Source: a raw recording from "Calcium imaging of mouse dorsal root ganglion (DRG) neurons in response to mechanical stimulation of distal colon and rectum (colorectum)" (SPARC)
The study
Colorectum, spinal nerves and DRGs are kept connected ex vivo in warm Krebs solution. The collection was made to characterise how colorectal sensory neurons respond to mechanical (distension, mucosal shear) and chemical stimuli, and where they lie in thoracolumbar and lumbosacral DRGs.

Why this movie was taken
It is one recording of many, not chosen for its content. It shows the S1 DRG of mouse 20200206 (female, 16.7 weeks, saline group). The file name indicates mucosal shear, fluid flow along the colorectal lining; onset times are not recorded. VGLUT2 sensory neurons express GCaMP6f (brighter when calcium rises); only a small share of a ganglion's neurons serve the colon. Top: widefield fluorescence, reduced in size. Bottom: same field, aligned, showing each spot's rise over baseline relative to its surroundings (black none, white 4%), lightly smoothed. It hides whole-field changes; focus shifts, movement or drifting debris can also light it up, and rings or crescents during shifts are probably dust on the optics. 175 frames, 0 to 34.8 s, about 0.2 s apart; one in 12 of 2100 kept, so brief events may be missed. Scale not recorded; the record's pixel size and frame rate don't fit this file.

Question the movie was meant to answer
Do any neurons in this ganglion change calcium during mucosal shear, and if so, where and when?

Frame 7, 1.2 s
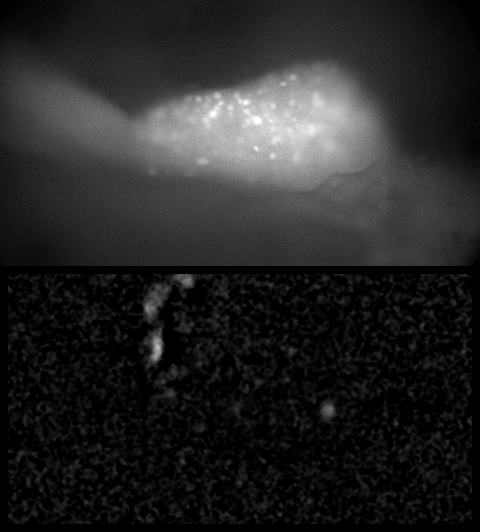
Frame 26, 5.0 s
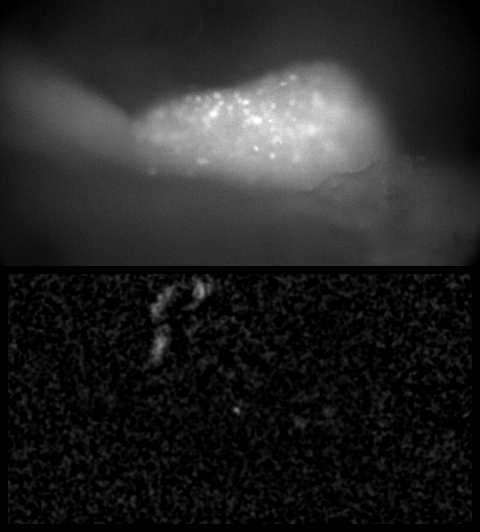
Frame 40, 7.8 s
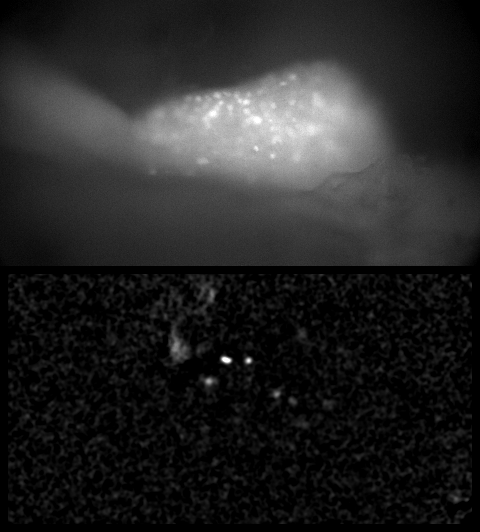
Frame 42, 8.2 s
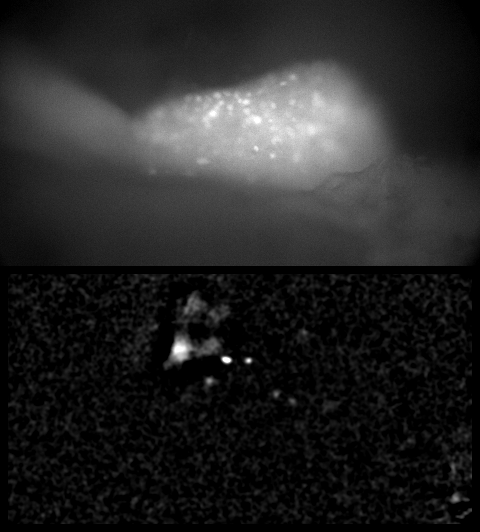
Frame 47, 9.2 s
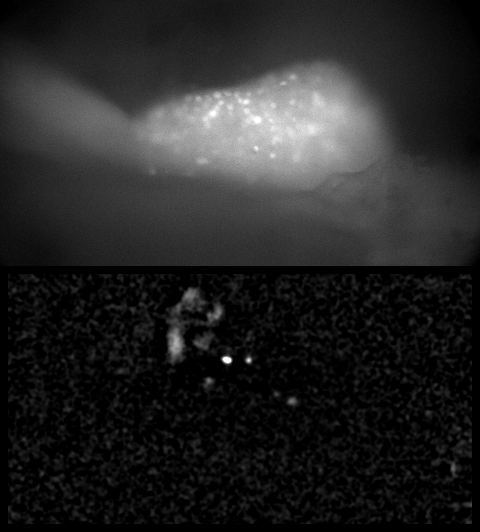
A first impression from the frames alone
Several separated somata are recruited within about 1 s of a small ganglion shift. Frames: the ganglion moves by a fraction of a soma width at about 5.2 s, and between 5.4 and 6.0 s several separated somata leave baseline while most neighbours do not. Their later courses differ (ramp, plateau, early peak), so one focus or motion artefact explains them poorly. Knowledge: soma GCaMP follows invading spikes. Inference: a shared mechanical drive, either through endings in the gut or through traction on the nerve exciting axons directly. The recording alone cannot separate mucosal shear from wall pressure or tugging. An earlier study of this preparation (PMC6513768) found no S1 neurons of the class responding to both shear and all distension pressures, so a shear-driven S1 group would be worth confirming.

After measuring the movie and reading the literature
Gut flow wakes several S1 neurons almost together
In one mouse, four previously quiet nerve cells in a sacral ganglion lit up within 0.6 s of a tiny tissue shift in a gut-flow recording, and at least three of the four did so again in each of three other recordings, two of them probably of gut stretching.

Two things this report needs could not be tested: no flow or pressure log exists, and no unstimulated movie was available. The link from movement to flow onset is therefore inferred.

What is seen is a group response in one S1 ganglion. The tissue moves by about a fifth of a display pixel at 5.2 s, and 4 of 4 quiet somata brighten 0.2-0.6 s later, reaching about 12, 4, 3 and 1.5%. The right member of the bright pair also rises but was already active, so it was not recruited from silence. Cells picked without looking at this movie give the same answer: 5 of 8 sites that respond to the first distension step rise here, and 3 do not clearly.

Raw-data handling is unlikely to have produced it. The measurements use the fluorescence panel, not the temporally smoothed map; onsets hold over twelve detection rules and rises without registration. Models of shift, blur and focus predict far too little, though a shift three times larger could approach the weakest cell. Keeping one frame in 12 hides brief spikes and any order finer than 0.2 s, and size reduction in a widefield image can mix neighbours. Whether the depositors had already stabilised the file is unknown.

It repeats in 3 of 4 other movies of this mouse, with 3 of 4 cells following the shift by 0.4-0.6 s each time. The fourth movie, focused elsewhere, shows only faint and later rises. In a second mouse, 2 of 3 responders start about 1 s after movement and one later.

A shared mechanical drive is thus well supported; its route is not. Wall stretch accompanying flow is my preferred reading at about even odds, because two distension responders also rise weakly during a displacement hump in another shear recording. Against it, 3 of 8 distension responders do not clearly rise here, one cell in that other recording starts before the shift, and correlation with displacement is inconsistent. Traction is unlikely but not excluded: two cells change at the shift back. A count of automatic spots did not peak at the shift, and that picker missed two responders.

The response type is known from PMC7991386 and PMC6513768. What is left is small: two cells, perhaps three, respond to both stimuli, whereas PMC6513768 found no dual-class cells among about 66 in S1. Such fibres are common in the pelvic nerve, whose cell bodies lie in L6-S1, so this is a modest lead from one mouse. Shear at clamped pressure, with logs, would settle it.

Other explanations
1) Muscular-mucosal afferents answering shear itself: dual responsiveness fits; 3 of 8 distension responders staying silent also fits; inseparable from pressure here; about 0.3. 2) Traction exciting axons directly: shift precedes response; three of four cells decay while displacement holds, but (93,226) stays up to about 21 s and returns at 23-34 s; at the shift back (93,226) rises 0.4-1.0% and (94,248) falls, so this is not cleanly excluded; about 0.1. 3) Motion, focus or registration artefact: predictions at most 0.25% for the actual shift, 0.14% for the gradient and focus fit. A shift three times larger could give 1.73% at some spots, near the size of the weakest cell; under 0.02 for the three strongest, about 0.1 for (112,250). 4) Chance coincidence of spontaneous firing: spontaneous activity exists in (94,248), (143,236) and (140,329), but the event is the largest even with free choice of positions, and it repeats; about 0.02. 5) Optical spill from one cell: separated positions and different courses argue against it; widefield blur could still mix neighbours.

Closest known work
Nearest: PMC6513768 (opened), same preparation. Same: shear and distension evoke GCaMP6f in S1 somata. Differs: its S1 cells (8.3% of 791, about 66) were 19.7% mucosal, 34.8% low-threshold and 45.5% high-threshold muscular, none muscular-mucosal; here two cells respond in two shear recordings and at all four presumed steps in two distension recordings. PMC7991386 (opened): same method, lumbosacral classes pooled. PMC6288476 (opened): muscular/mucosal afferents are about 25% of mechanosensitive pelvic afferents, with pelvic cell bodies in L6-S1, so a few in S1 would be expected. PMC3791392 (opened): stretch-evoked calcium in rectal endings, not somata. Left as new: two, perhaps three, S1 cells in one mouse with a dual response, and the onset lag from the ganglion shift.

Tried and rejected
Wrong coordinate (155,236) for the pre-shift spot found nothing; corrected to (143,236). Static shift, blur, and gradient-plus-focus fit were tried as artefact explanations and rejected. Withdrawn: the 3-of-128 spot count as a responder count, since the picker missed two responders, and the statement that the shift back has no effect, since (94,248) and (93,226) change there. Counts of rising automatic spots peak at 4 of 128 at 9.0 s, not at the shift, so that test does not support synchrony; the picker's omissions weaken it. Correlation with displacement was inconsistent. Dust near (97,166) excluded. Searches for a chemosensitivity paper and for axon traction found nothing closer.

